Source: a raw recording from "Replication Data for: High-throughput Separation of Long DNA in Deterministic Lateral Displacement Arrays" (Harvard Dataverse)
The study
The authors drive purified, dye-stained DNA by pressure through PDMS micropillar arrays (deterministic lateral displacement) and examine how DNA length, concentration and flow speed affect its sideways position. There are no cells or enzymes; motion is passive transport.

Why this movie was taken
It is one of a set filmed at the array inlet and outlet at several pressures, in two colours, to compare the lateral distributions of two DNA lengths run as a mixture: phage T4 (166 kbp, 8 µg/mL) and phage lambda (48.5 kbp, 24 µg/mL). The sample enters along one side, beside DNA-free buffer. Here the outlet region is seen at 3000 mbar, mean gap speed about 34 mm/s, the highest pressure used. Grey is widefield Cy5 fluorescence of YOYO-3-stained lambda DNA; T4 was filmed separately. Pillars are unstained (pitch about 18 µm, gaps 2.8 µm, row shift 1/50). Flow is inferred to run bottom to top. 10x, 1.6 µm/pixel; 148 consecutive frames, 101.7 ms apart, exposure 100 ms, 14.96 s in all. Flow start time is unknown. DNA crosses many pillars per frame, so single molecules are blurred out and apparent pattern motion may be aliased. Contrast is fixed, gamma 0.7.

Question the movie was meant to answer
Where across the array width does the lambda DNA lie at the outlet at this pressure, and how does that distribution behave over time?

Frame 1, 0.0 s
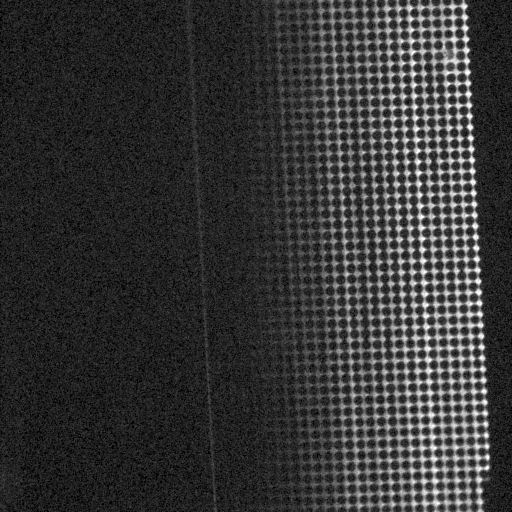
The system is a solution of lambda DNA driven through a lattice of pillars. At rest each 48.5 kbp molecule is a loose coil about a micrometre across. In deterministic lateral displacement, the slightly shifted rows split the flow into narrow streams. A particle too large for the stream beside a pillar is bumped sideways at every row, while a smaller one zigzags along with the mean flow. The usual empirical formula [PMC7770818] puts that limit near 0.6 µm for these gaps and row shift, so a resting coil could be bumped. DNA is soft, however: at about 34 mm/s through 2.8 µm gaps, shear probably stretches the coils far from their resting shape, and neighbouring molecules may interact. The movie asks where lambda ends up under these conditions, and whether that position is steady.

Lambda DNA already fills the outlet on one side. YOYO-3 signal is strongest in the gaps beside the side wall, stays high across roughly ten pillar columns, then fades over about ten more rather than ending sharply. The unstained pillars exclude DNA. A faint line follows a single pillar column about 25 columns from the wall. A T4 recording of this outlet shows that the array continues for about 30 columns, so the line is not the far wall but probably DNA, or a stained clump, bumped well beyond the band. Fluid needs roughly 70 ms to cross the field, less than one exposure, so the signal reports local DNA concentration. One frame cannot show whether lambda was displaced here or simply stayed near its entry side.

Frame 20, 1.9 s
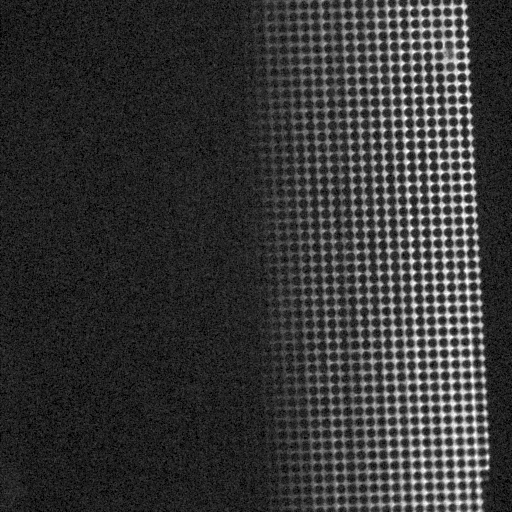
The lateral distribution of lambda at the outlet is unsteady: the amount of DNA arriving in individual pillar columns changes within a tenth of a second. The columns beside the side wall stay consistently rich in DNA, but the outer flank keeps changing. Narrow DNA-rich lanes cross it at 0.3 s, it is relatively depleted around 1.0 s, and by 1.9 s it is smoother and reaches about two columns farther out than at the start. With successive states this different, the wider reach is better read as fluctuation than steady broadening.

The far line of 0.0 s is absent from the next exposure, as expected for DNA or a stained clump passing once; at this speed a single bright object could draw such a line in one exposure. It kept to one pillar column along the whole field, over which the mean flow crosses about one column, so its source was probably being bumped at every row. Probably the arriving DNA is uneven, with entangled or concentrated parcels carried down different columns; fluctuating inflow could do the same. Neither the routes nor the cause can be resolved here.

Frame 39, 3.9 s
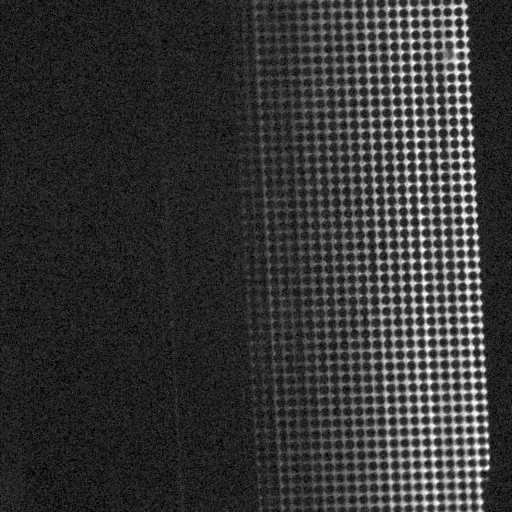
The flank of the lambda band gains DNA for about half a second and then loses it, while the core against the side wall hardly changes. From 2.1 to 2.5 s one lane runs 17 columns from the wall in five successive exposures, and lanes 19, 20 and 21 columns out each last three to five. Fluid crosses the field in roughly 70 ms, so these are sustained streams, not single passing objects. By 2.4 s the outermost columns carry about a third more DNA than usual. The lanes then scatter: one lies 18 columns out at 2.8 s, 16 at 3.3 s and 19 at 3.9 s, and they are nearly absent at 3.6 s. By 3.9 s the brightest DNA occupies roughly the eight columns nearest the wall, beside a dimmer shoulder.

Far more displaced lanes flash 27 columns out at 2.2 s, 25 at 2.7 and 3.1 s, and faintly 28 at 3.8-3.9 s, only two columns from the far side of the array. Such recurrence favours occasional DNA-rich parcels over a one-off contaminant. These are probably aggregates or entangled molecules that behave as larger particles and are bumped farther, though T4 crosstalk is possible. Each keeps to one pillar column across the field, as expected of a bumped particle.

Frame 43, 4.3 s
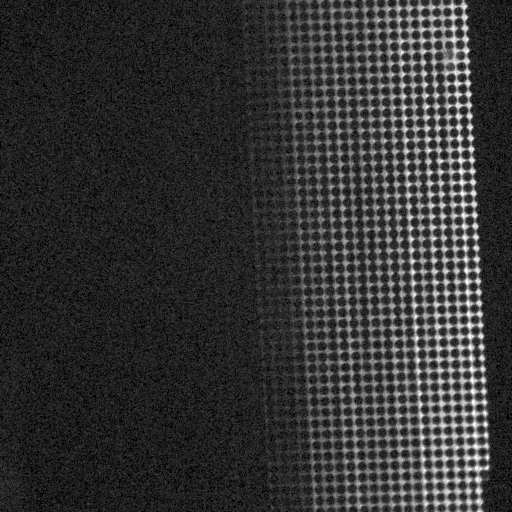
Lambda DNA first withdraws from the flank, then arrives in slightly smaller amount across the whole band. The dim shoulder of 3.9 s smooths into a graded decline at 4.0 s, when the outer flank carries about a third less DNA than usual. At 4.1 s the outer edge stays drawn in while an intense lane runs about five columns from the wall, with dimmer columns between the core and a weaker lane farther out. By 4.2 s the flank has refilled. At 4.3 s DNA forms a flatter plateau about 15-16 columns wide, ending fairly abruptly in a faint fringe, and a lane runs one column farther out than at 4.1 s.

The plateau at 4.3 s comes partly from core columns losing DNA: core and flank are both about a tenth below their usual level, so DNA was not simply moved from one to the other. A dip in supply would do this, and a change in illumination cannot be excluded. Strongly stretched DNA can also destabilize flow among pillars, but large waves have been reported at about 400 µg/mL, some four times the lambda overlap concentration [PMC10893274], far above the 32 µg/mL of total DNA here. The far lane is gone, consistent with brief passages.

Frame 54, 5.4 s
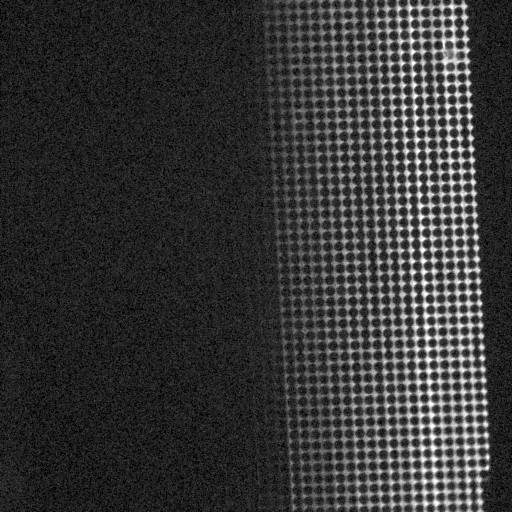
Lambda DNA passes through more distributions, repeatedly losing and regaining a clear outer boundary. By 4.5 s the lane that edged the plateau is gone, DNA is still somewhat sparse in core and flank alike, and a thin lane runs 21 columns out, well beyond the main flank. By 4.7 s the decline is gradual; at 4.9 s narrow lanes run 13 and 16 columns from the wall. At 5.0 s a sharper edge forms about 17 columns out. A lane marks an edge 18 columns out at 5.2 and again at 5.4 s, but at 5.1 s the decline is graded and at 5.3 s the edge is softer. Edges therefore recur in much the same place without being continuously present.

At 5.4 s the richest DNA lies about five columns from the wall, so enrichment is not always greatest in the wall column itself. A faint lane at 5.2 s, about 27 columns out, repeats the far-displaced passages, probably aggregates. Because DNA regains sharp edges after smooth states, simple diffusive spreading cannot explain the changes; DNA arriving unevenly in individual columns, through varying supply or flow upstream, remains likelier.

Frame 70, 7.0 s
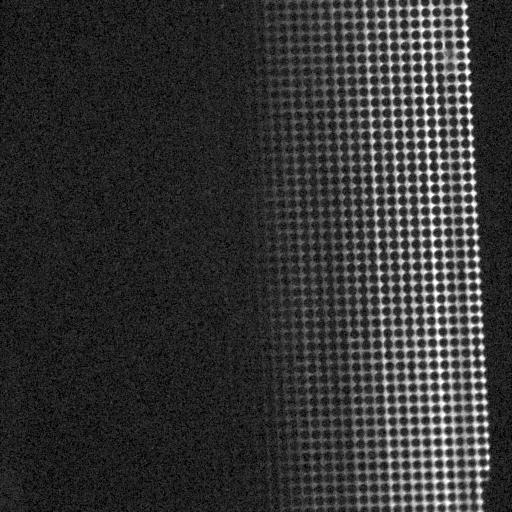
Lambda DNA keeps fluctuating, and this interval ends with a depleted flank beside an almost unchanged core. At 5.5 s thin lanes run 18 and 21 columns from the side wall; the outer one persists to 5.7 s, in the column where a lane ran at 4.5 s, and so outlasts the DNA passing through it. The flank refills by 5.9 s. At 6.2 s DNA spreads over about 18-19 columns, with an intense lane 5-6 columns from the wall. From 6.5 s the outer half is dimmer and graded. By 7.0 s a clear step separates a core of about nine columns, with its own bright lane about four columns out, from a weak flank reaching about 18.

The return of similar flank lanes shows that the band fluctuates within limits rather than progressively widening. The dense look of 7.0 s comes mainly from the flank: the outermost columns carry about a fifth less DNA than usual, while the core gains only a few percent. DNA missing from the flank therefore need not have moved into the core; the flank may simply have received less. No far-displaced lane is evident, so any aggregates must pass intermittently.

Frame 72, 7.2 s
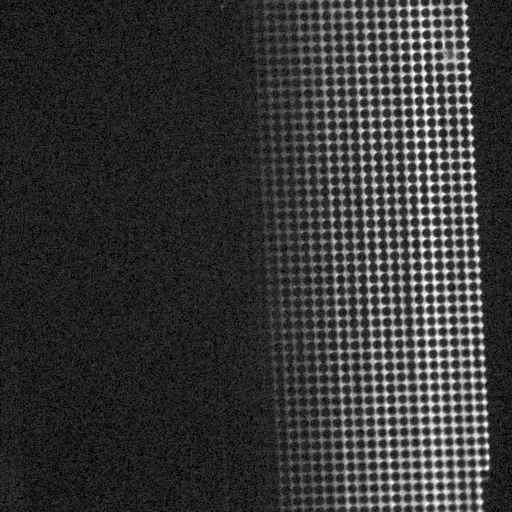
The flank of the lambda band fills within two exposures while the core keeps nearly all its DNA. At 7.1 s the step about nine columns from the side wall has softened into a slope, and the bright lane inside the core has weakened. By 7.2 s DNA forms a broad shoulder to about 13 columns, bounded by a modest step, beyond a richer zone of roughly six columns at the wall. The columns 8-13 out now carry about a third more DNA than at 7.0 s, yet the eight wall-side columns together change by only a few percent and end where they began. The weak fringe still ends near 18 columns.

At 34 mm/s in the gaps, and more slowly in the wider spaces between them, fluid crosses the field in roughly 70 ms. The DNA in view is thus replaced once or twice per exposure, and these are successive arrivals from upstream, not coils seen diffusing sideways. The contrast between core and flank fell because the flank gained, not because the core gave DNA up, so a richer supply to the flank columns is a simpler reading than exchange across the band. No far-displaced lane passes.

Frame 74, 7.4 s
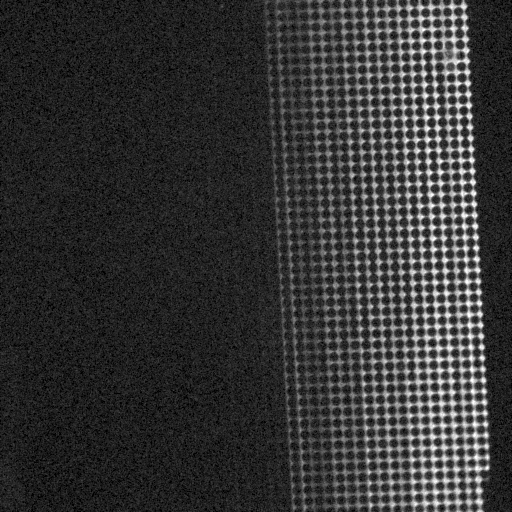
The lambda band restructures again: its outer fringe first weakens, then DNA gathers into a sharp outer boundary one exposure later. At 7.3 s the shoulder loses contrast but still reaches about 14 columns from the side wall, beyond which the DNA fades diffusely. By 7.4 s two thin neighbouring lanes mark the edge, about 17-18 columns out, with a depleted strip just inside them. The inner step has drawn in to about 11 columns, and the half-dozen columns beside the wall are rich in DNA.

This edge lies close to where boundaries formed at 5.0-5.4 s, so DNA may repeatedly be steered toward a similar outer limit, perhaps the border with the buffer stream. A sharp edge following a blurred one cannot come from diffusion; the lanes must be newly arriving DNA that was already concentrated in those columns upstream. Entangled parcels, pulsed inflow or unstable flow could each do that, and nothing in the frames separates them. The lanes' persistence is still unknown.

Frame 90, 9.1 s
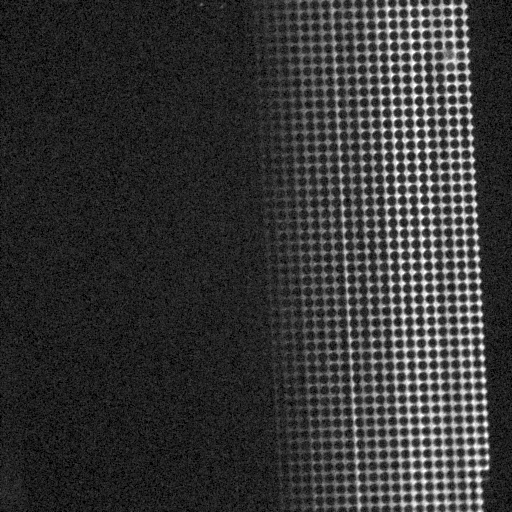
Lambda DNA in the flank keeps changing beside a steadier core about eight or nine columns wide, and a fringe stream temporarily reaches farther from the side wall. The focused edge of 7.4 s has given way by 7.7 s to a lane 15 columns out. At 8.5 s a lane appears 21 columns out and stays in that column through 8.8 s, joined then by another one column farther, so the earlier limit near 18 is not fixed. Lasting several exposures, far longer than fluid takes to cross the field, it is a sustained stream. At 8.8 s an intense lane also bounds the core beside a dim flank; by 9.1 s that flank is partly refilled, the fringe has drawn in to about 19, and a lane runs some 12 columns out. Uneven DNA supply or unstable flow upstream could produce these streams.

Two neighbouring far lanes appear at 7.9 s, 24 and 25 columns out, and are gone by the next exposure. The brighter uses the same column as lanes at 0.0, 2.7 and 3.1 s, which suggests that rare aggregates, bumped at every row, reach a reproducible exit. The fainter one shows only in the downstream part, perhaps an object already partway through when the exposure began.

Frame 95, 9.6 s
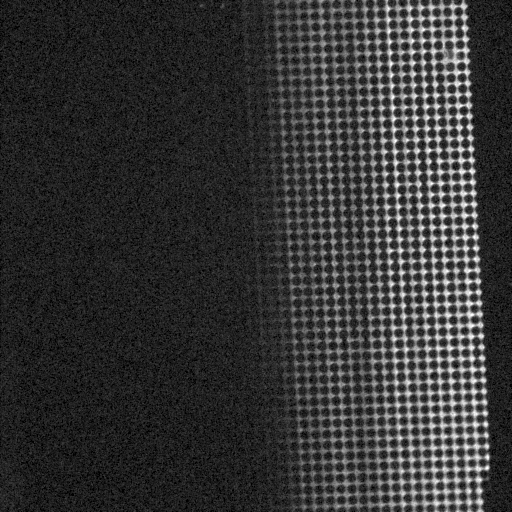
Lambda DNA changes here from a flank that fades gradually to a two-step profile with a fairly clear outer limit. The lane 12 columns from the side wall has faded by 9.2 s, leaving a smoother decline with a weak lane about 18 columns out, and at 9.3 s a thin lane skirts the fringe near 20. At 9.4 s DNA forms a shoulder to about 16-17 columns, and a bright lane bounds the core some 7 columns out; by 9.5 s a lane lies nearer 9. At 9.6 s a core of about eight columns gives way to a flatter flank ending near 17-18, with only a faint fringe to about 22.

These lanes occupy different columns in nearly every exposure, so most are brief arrivals rather than fixed routes, whereas the outer limit near 17-20 columns recurs. That limit may reflect the sample-buffer border, within which DNA arrives unevenly column by column; why it is uneven cannot be seen here. The wall-side enrichment persists throughout.

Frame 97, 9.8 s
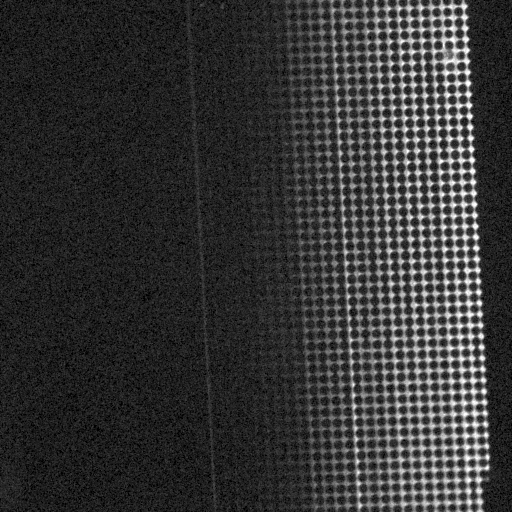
The outlet distribution flips from a graded decline to a broad plateau within one exposure, again with fresh DNA arriving rather than coils moving sideways. At 9.7 s the two-step profile is lost: lambda DNA is concentrated in the half-dozen columns beside the side wall and fades smoothly outward. By 9.8 s DNA fills about 12 columns more evenly, ending at a thin, bright lane. Beyond it a weak flank ends near 16, with a fringe to about 20, so the plateau gained DNA while the outer flank stayed poor.

A faint far lane also appears at 9.8 s, about 25 columns out, close to earlier passages, and spans the field between the same pillar columns. That again favours rare aggregates bumped consistently. The inner lane is just as narrow, so it may be a clump on a less displaced path, or DNA focused at the plateau's edge by unstable flow; one exposure cannot decide.

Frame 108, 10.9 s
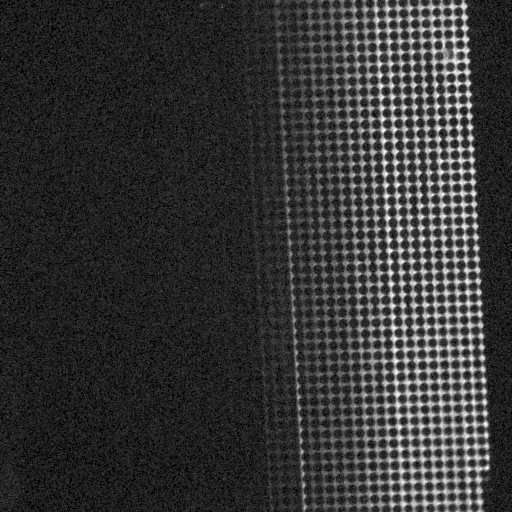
Lambda DNA arrives as a core with a weak flank, the flank fills for a few exposures, then a sharp outer boundary appears. By 10.0 s the plateau has given way to a core of about eight columns beside the side wall, edged by a bright lane, with a weak flank reaching about 19. The core edge lies near seven columns at 10.2 s and eight at 10.4 s. DNA refills the flank from 10.5 s, when a lane already runs 17 columns out, and at 10.7 s forms a core of about six columns with a broad shoulder. By 10.9 s a thin lane bounds the band 17 columns out, with a faint fringe to about 20 and a brighter lane inside at eight.

Core edges near seven to nine columns and outer limits near 17-20 keep recurring. These are where the average profile itself steps down, so the recurrence probably reflects one persistent distribution, with DNA-rich and DNA-poor lanes superimposed, rather than flow switching between preferred states. A bright far lane at 10.4 s, again about 25 columns out, strengthens the case for rare aggregates bumped to a reproducible exit.

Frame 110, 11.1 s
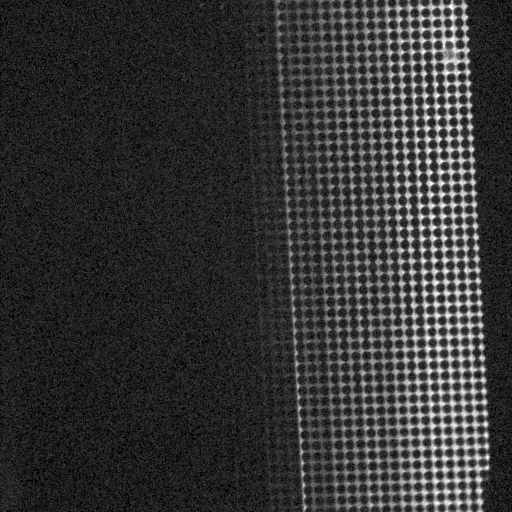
The lambda DNA holds a sharp outer boundary while the distribution inside it changes. The thin lane bounding the band stays in the same column, about 17 from the side wall, in all three exposures, and the fringe beyond remains weak, fading further by 11.1 s. Inside, the bright lane eight columns out is lost at 11.0 s, leaving a core about a tenth dimmer and flatter, with a weak lane about 10-11 columns out. By 11.1 s the DNA is richest in the first five or six wall-side columns, and the core as a whole is back to its usual level, while the inner flank is no fuller.

The DNA in view is replaced once or twice per exposure, so this boundary outlasts individual molecules. It is therefore a sustained stream rather than one passing aggregate, and it uses the column that carried one at 2.1-2.5 s; DNA may be focused along the sample-buffer border. In a separate recording at this pressure T4 is richest in the same column, so some crosstalk cannot be excluded. The interior changes while the edge holds, so the two are at least partly independent.

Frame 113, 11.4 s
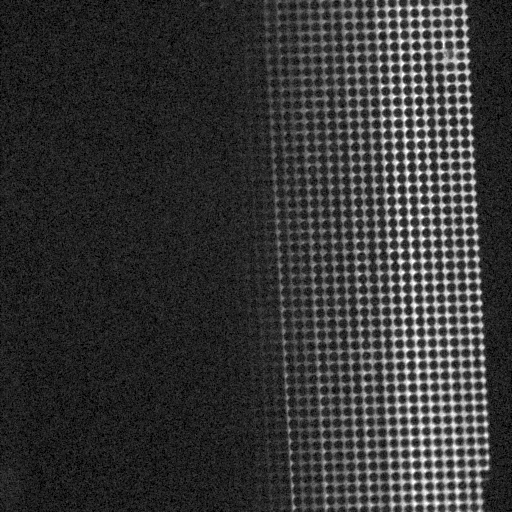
The lambda boundary stream that held through 11.1 s now breaks up and re-forms, and its pieces suggest the change was carried in from upstream. At 11.2 s the edge lane survives faintly at the downstream end but is mostly lost upstream, while DNA draws back toward the side wall and a bright lane bounds it about 10-11 columns out. At 11.3 s that lane is gone and an edge reappears in the old column, about 17 out, clearest in the upstream half. By 11.4 s it lies one column farther out, weaker than before, around a core of about eight columns with a dim, graded flank.

These lengthwise contrasts are expected if the inflow changes during an exposure, and support the inferred flow direction. The edge is therefore sustained only for a few exposures, but its return close to the same place favours a recurring focusing position, probably near the buffer border, disturbed by unstable flow or uneven inflow.

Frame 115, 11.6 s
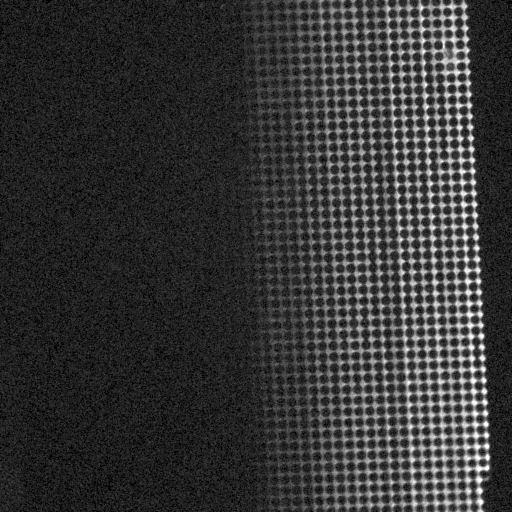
The lambda band opens outward, then loses its sharp edge. At 11.5 s a faint boundary lane lies about 20 columns from the side wall, two farther out than at 11.4 s, while the dense core has given way to a step: DNA is richest in about seven columns at the wall, and an intermediate shoulder ends at lanes 12-13 columns out. By 11.6 s both the boundary lane and the shoulder's edge have largely gone. DNA fills the flank more evenly to about 15-16 columns, then fades to a weak fringe near 20, and the columns right at the wall are now richest.

Between these two exposures the flank loses some DNA while the core stays level, so the smoother look is not core DNA spreading outward. The outermost columns had gained about a fifth at 11.5 s while the core dropped only a few percent, which fits extra DNA arriving in those columns better than an exchange alone. The edge lay at 17, 18 and then 20 columns within a few exposures, which weakens my idea of one recurring focusing position. A shifting sample-buffer border would explain it, but so would separate lanes arriving in different columns.

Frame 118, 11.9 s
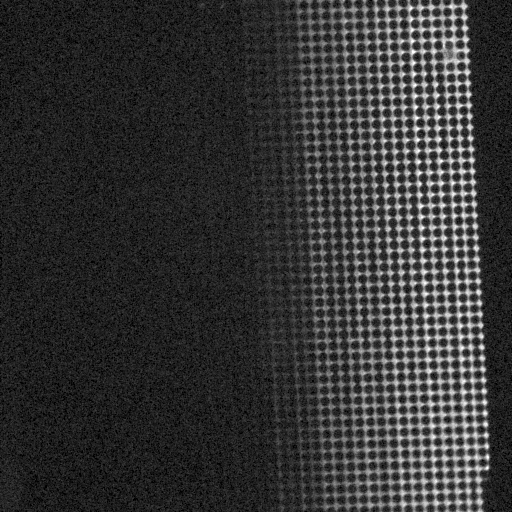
The lambda band regains a sharp outer boundary, then draws inward while its inner structure holds for a time. By 11.7 s a thin lane bounds the DNA about 17 columns from the side wall; the edge moves to about 16 at 11.8 s and 15 at 11.9 s, leaving the fringe beyond it much poorer in DNA. A sample-buffer border that shifts sideways could give this stepwise retreat. So could falling sample inflow, or lanes that happen to end in successive columns, because a three-exposure sequence is short.

The inner step, already visible at seven columns at 11.6 s, sharpens into a bright lane at 11.7 s and remains, weaker, in that column at 11.8 s. It spans two exposures, longer than fluid takes to cross the field, so it may be a short stream, though one long DNA-rich parcel straddling both would look the same. By 11.9 s it has dissolved into an evenly rich core and a fuller inner flank. Two faint fringe lanes, about 17 and 19 columns out, are strongest in the upstream half then, perhaps new arrivals.

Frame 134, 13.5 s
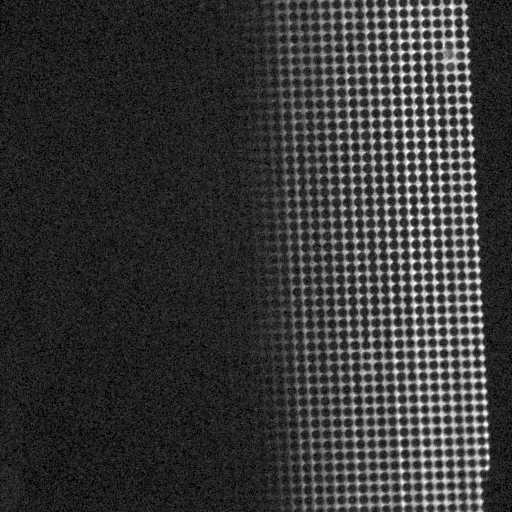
The flank of the lambda band thins and refills again, ending in a broad band. By 12.2 s the boundary of 11.9 s has given way to a well-filled flank with lanes about 11, 17 and 20 columns from the side wall, beside a core brightest about five columns out. One exposure later the inner flank is poorer, and at 12.4 s the flank fades diffusely to about 20 columns. At 12.7 s DNA is slightly richest 4-5 columns out, and a thin lane runs about 20 columns out. A sharp edge then forms at 15 columns by 13.0 s, but by 13.2 s an intense lane bounds an eight-column core. By 13.5 s the core is less contrasted and a fuller flank ends near 17.

At 13.5 s the flank carries a fifth more DNA than usual while the core is at its normal level, so the flank did not fill at the core's expense. Uneven supply to individual columns explains this more simply than exchange across the band, although unstable flow may contribute. A far lane at 13.0 s lies 25 columns out, in the very column used at 0.0, 2.7, 7.9, 9.8 and 10.4 s, which supports a reproducible exit. Other far lanes have run up to three columns away, so probable aggregates may still vary in size or entry position.

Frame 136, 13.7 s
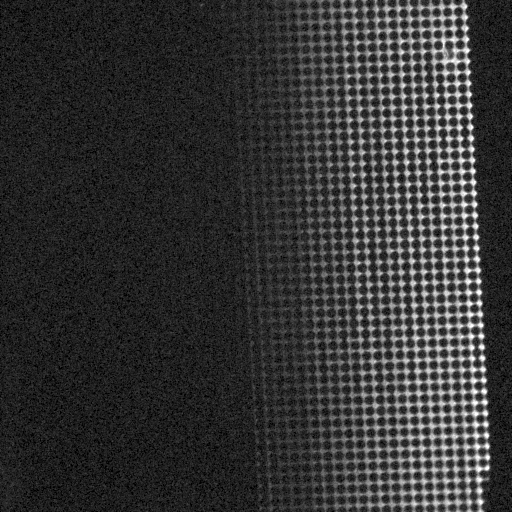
The lambda DNA gathers into a lane with a firm outer boundary, then loses both as its weak flank spreads outward. At 13.5 s a lane eight columns from the side wall is already slightly clearer at the upstream end. By 13.6 s it is more intense and runs through most of the field in that same column, as expected of a stream carried in from upstream. The flank outside it dims but now ends sharply near 18 columns.

By 13.7 s the lane has dissolved. DNA is richest near the wall and fairly high to about 10-11 columns, with a step that softens toward the upstream end. A poor flank reaches farther out, where thin lanes run about 20 and 21 columns from the wall. This broader footprint is mostly dilute DNA: the outer columns together carry less than before, so the band has not widened in any useful sense. A sideways shift of the sample-buffer border or separate lanes arriving in the fringe would look alike. The edge again moves from about 18 to 21 columns, so no steady outer edge is being approached.

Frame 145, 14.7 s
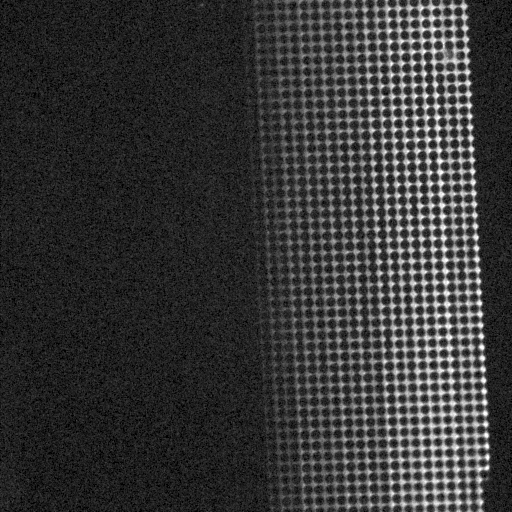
The flank of the lambda band keeps changing until almost the end of the movie, finishing broad and well filled. At 13.8 s DNA is concentrated in six or seven wall-side columns, with a weak flank and lanes near 17 and 21. The inner flank has refilled by 14.0 s, with a fringe ending near 20. At 14.2 s an intense narrow lane runs 15 columns out; after further change, a weaker lane returns in that column at 14.5 s. By 14.7 s a core of about nine columns gives way to a well-filled flank ending near 19-20. At the upstream end the fringe just beyond 20 columns is already dimmer, so a narrower distribution may be arriving.

A faint far lane at 14.2 s, about 24 columns out, adds another probable aggregate. Overall, lambda stays enriched at the side wall while its outer limit wanders between roughly 15 and 22 columns. The core total has stayed within about a tenth of its average throughout, so the unrest is mainly in the flank and in single columns. Uneven DNA supply and unstable flow both remain possible; separating them, or measuring net displacement, requires the inlet.

